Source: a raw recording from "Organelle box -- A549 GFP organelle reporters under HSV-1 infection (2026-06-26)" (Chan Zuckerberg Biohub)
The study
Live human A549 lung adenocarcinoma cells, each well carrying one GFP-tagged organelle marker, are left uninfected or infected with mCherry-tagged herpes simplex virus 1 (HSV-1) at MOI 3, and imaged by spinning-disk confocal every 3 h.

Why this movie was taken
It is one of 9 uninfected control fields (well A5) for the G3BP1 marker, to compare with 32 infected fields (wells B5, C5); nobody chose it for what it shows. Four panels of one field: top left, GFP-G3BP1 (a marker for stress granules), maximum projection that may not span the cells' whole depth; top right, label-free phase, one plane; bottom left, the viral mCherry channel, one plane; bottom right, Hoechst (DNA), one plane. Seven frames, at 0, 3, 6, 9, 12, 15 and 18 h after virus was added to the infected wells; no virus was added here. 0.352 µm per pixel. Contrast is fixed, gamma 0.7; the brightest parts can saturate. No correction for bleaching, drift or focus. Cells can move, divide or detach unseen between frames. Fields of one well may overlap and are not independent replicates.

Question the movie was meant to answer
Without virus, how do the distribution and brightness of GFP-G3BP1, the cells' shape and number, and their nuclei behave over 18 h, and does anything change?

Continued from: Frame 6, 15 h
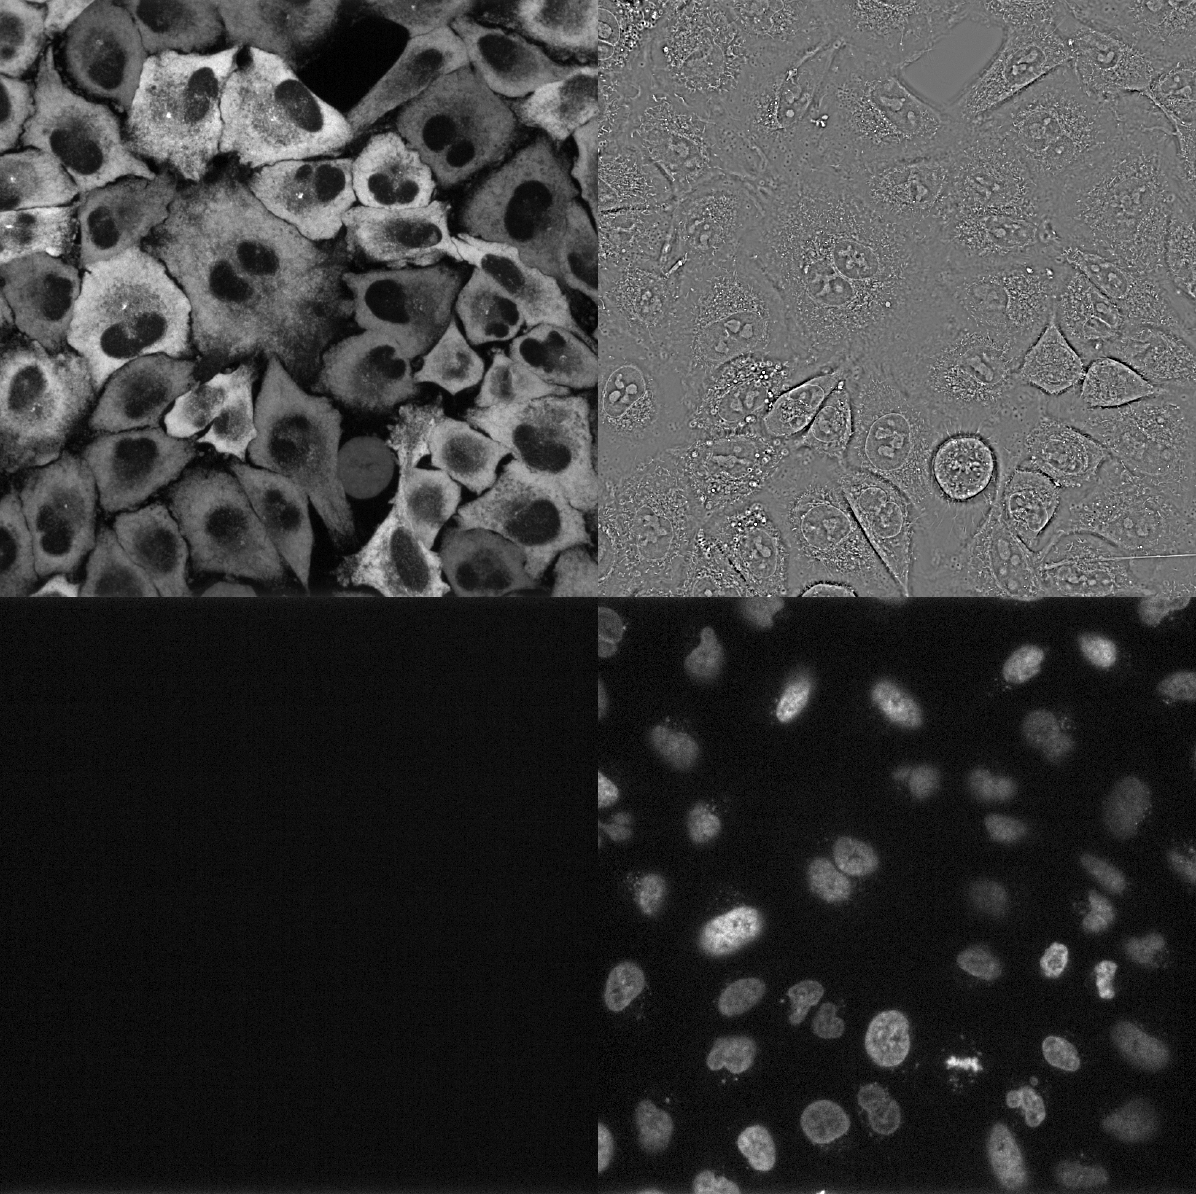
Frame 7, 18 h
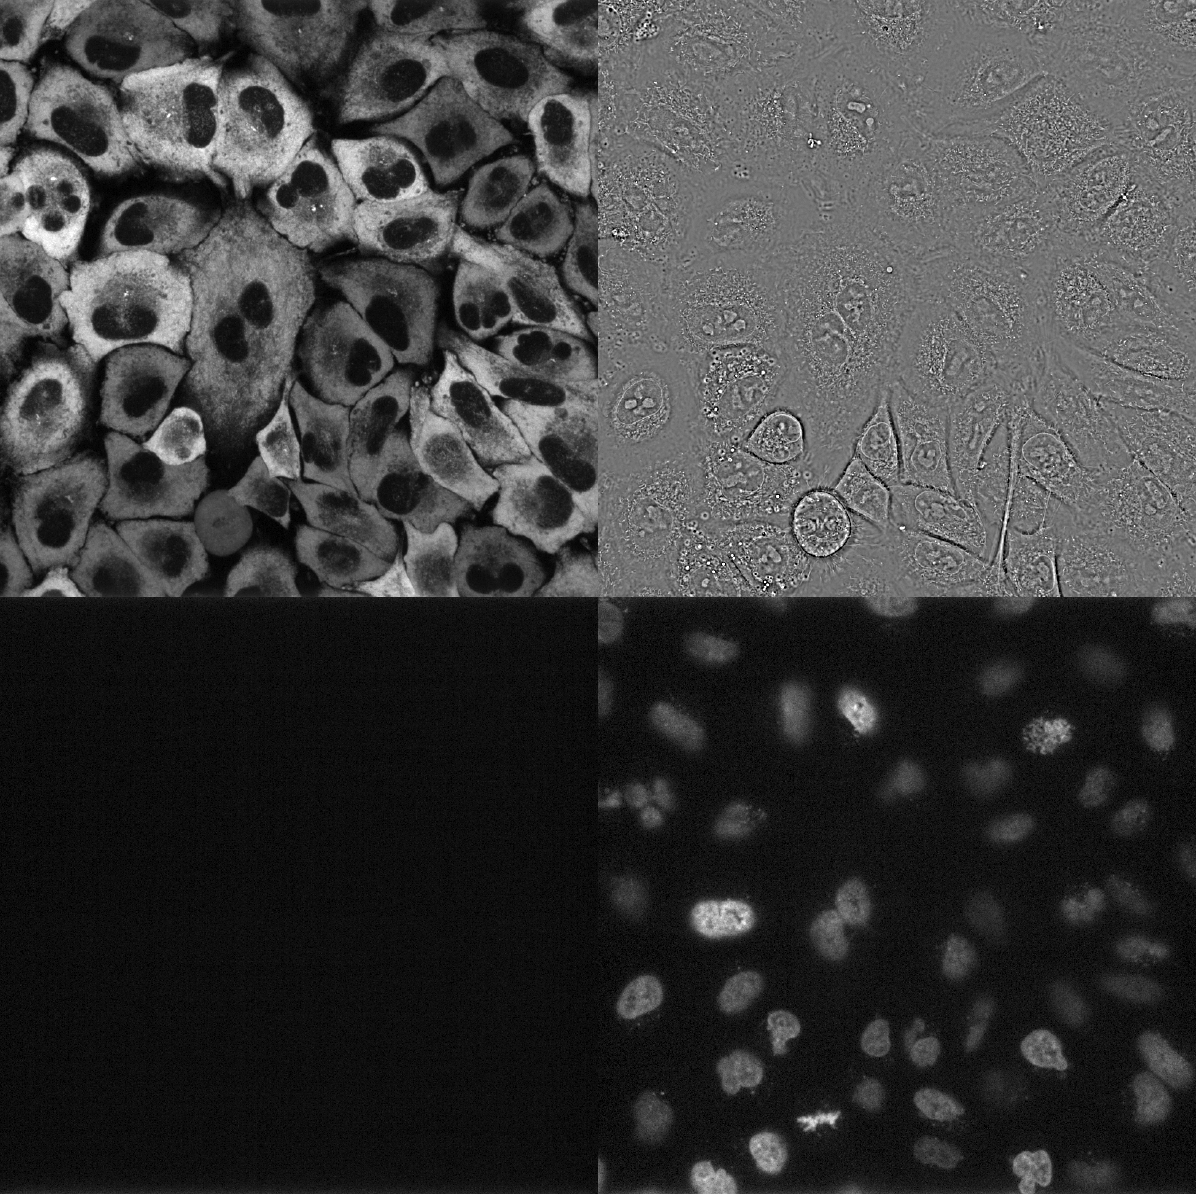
The culture ends the series still dividing and packing together, and two cells born in the first division are already starting the next. The daughters of the cell that was mitotic at 0 h can be followed at every time point. The one with the split nucleus now has a single mass of granular chromatin that still largely excludes G3BP1, suggesting prophase. Its sister, which had a large nucleus at 15 h, has given way to two small cells with a new boundary between them. One full cycle therefore took roughly 15 to 18 h, and a split nucleus did not prevent it.

The 15 h mitotic cell at lower centre is gone and two adjacent small cells near its site may be its daughters. A cell at the lower left has rounded up with a jagged chromosome bar and G3BP1 throughout.

The bright G3BP1 sisters at the left seem to have separated, one crawling away and the other staying compact. Cells have closed the open gap at the top, and the large binucleate cell has narrowed, probably squeezed by neighbours. A left-edge cell has several nuclear lobes or micronuclei, consistent with an earlier faulty segregation.

G3BP1 remains diffuse with sparse puncta and mCherry is empty, so widespread granules in infected wells could not be put down to growth or crowding alone.

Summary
G3BP1 stays dispersed while translation proceeds; from other work, it condenses with exposed mRNA when initiation stalls. Over 18 h these uninfected A549 cells kept it diffuse and excluded from interphase nuclei, while they grew from scattered cells covering about 40% of the field into a near-continuous sheet covering over 80%. At 0 h one cell was already rounded in mitosis, and it was replaced by two neighbours at 3 h. Both were followed to the end: by 18 h one had apparently divided and the other looked to be in prophase, so their cycle took roughly 15 to 18 h. Two cells were in prometaphase at 6 h and had been replaced by smaller cells at 9 h. Several more were dividing at 12 h, including one in anaphase, and mitoses continued at 15 and 18 h. In cells caught after nuclear envelope breakdown, G3BP1 spread through the whole rounded cell, and the new nuclei of the probable daughters excluded it again. Between divisions, cells crawled, pulled in tails and filled gaps. Faulty-looking chromosome alignment and lobed nuclei recurred, yet such cells usually appeared to complete division. No death was evident, though brief losses could fall between frames.

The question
Partly answered. G3BP1 stayed smooth with sparse puncta at all seven times; median cell brightness stayed within about 10%, and cell-to-cell differences persisted. The sharpest puncta did not accumulate: about 35 in the field at 0 and 3 h, 3 to 5 at 15 and 18 h, a fall that flatter or better-focused cells could partly explain. The main change was proliferation: nuclei rose from roughly 30 to 53, partly perhaps through migration, and many cells became smaller and more angular. Interphase nuclei stayed mostly intact, although many were lobed; condensation accompanied mitosis (0, 6, 9, 12, 15, 18 h). Median nuclear Hoechst signal rose about 1.5-fold by 9 h and then fell below its start, and it also rose and then fell in two other control fields, so it probably reflects staining or focus rather than chromatin. mCherry stayed empty. Granules lasting under 3 h could be missed. Two infected fields do show many scattered G3BP1 puncta from 6 to 9 h, rising from about 10 to over 100 by the same count, so such puncta would be detected here; whether they are stress granules is untested. This is one field, although two others from the same well also stayed diffuse.

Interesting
1. The large central binucleate cell apparently stayed undivided from 0 to 18 h while its neighbours multiplied, and two cells nearby completed about a full cycle. It could be arrested after failed cytokinesis, or merely cycling slowly; in human fibroblasts, failed cytokinesis alone did not cause arrest (PMC554097). Identity is fairly sure, arrest is a guess. Test with longer tracking, EdU and p21 staining.

2. Stray chromosomes (15 h) and lobed or multiple nuclei (0 h onward, including the left-edge cell at 18 h) suggest recurrent segregation errors. Yet cells with split or lobed nuclei re-entered mitosis at 12 and 18 h, so these defects did not stop the cycle. The nuclear shapes are clear; their cause is uncertain. A549 instability is possible, but Hoechst plus illumination could contribute. Image H2B-labelled cells every few minutes with and without Hoechst, and count lagging chromosomes.

3. The brightest G3BP1 cells stay diffuse, while small, often perinuclear puncta occur in a few cells. From other work, G3BP1 overexpression alone can drive granule assembly (PMC13036192); these expression levels apparently do not, and the puncta may not be stress granules. Confidence is moderate for the pattern, low for identity. Test with TIA1 or PABP co-staining, lysosome labelling, arsenite as a positive control, and cycloheximide, which should dissolve true stress granules.

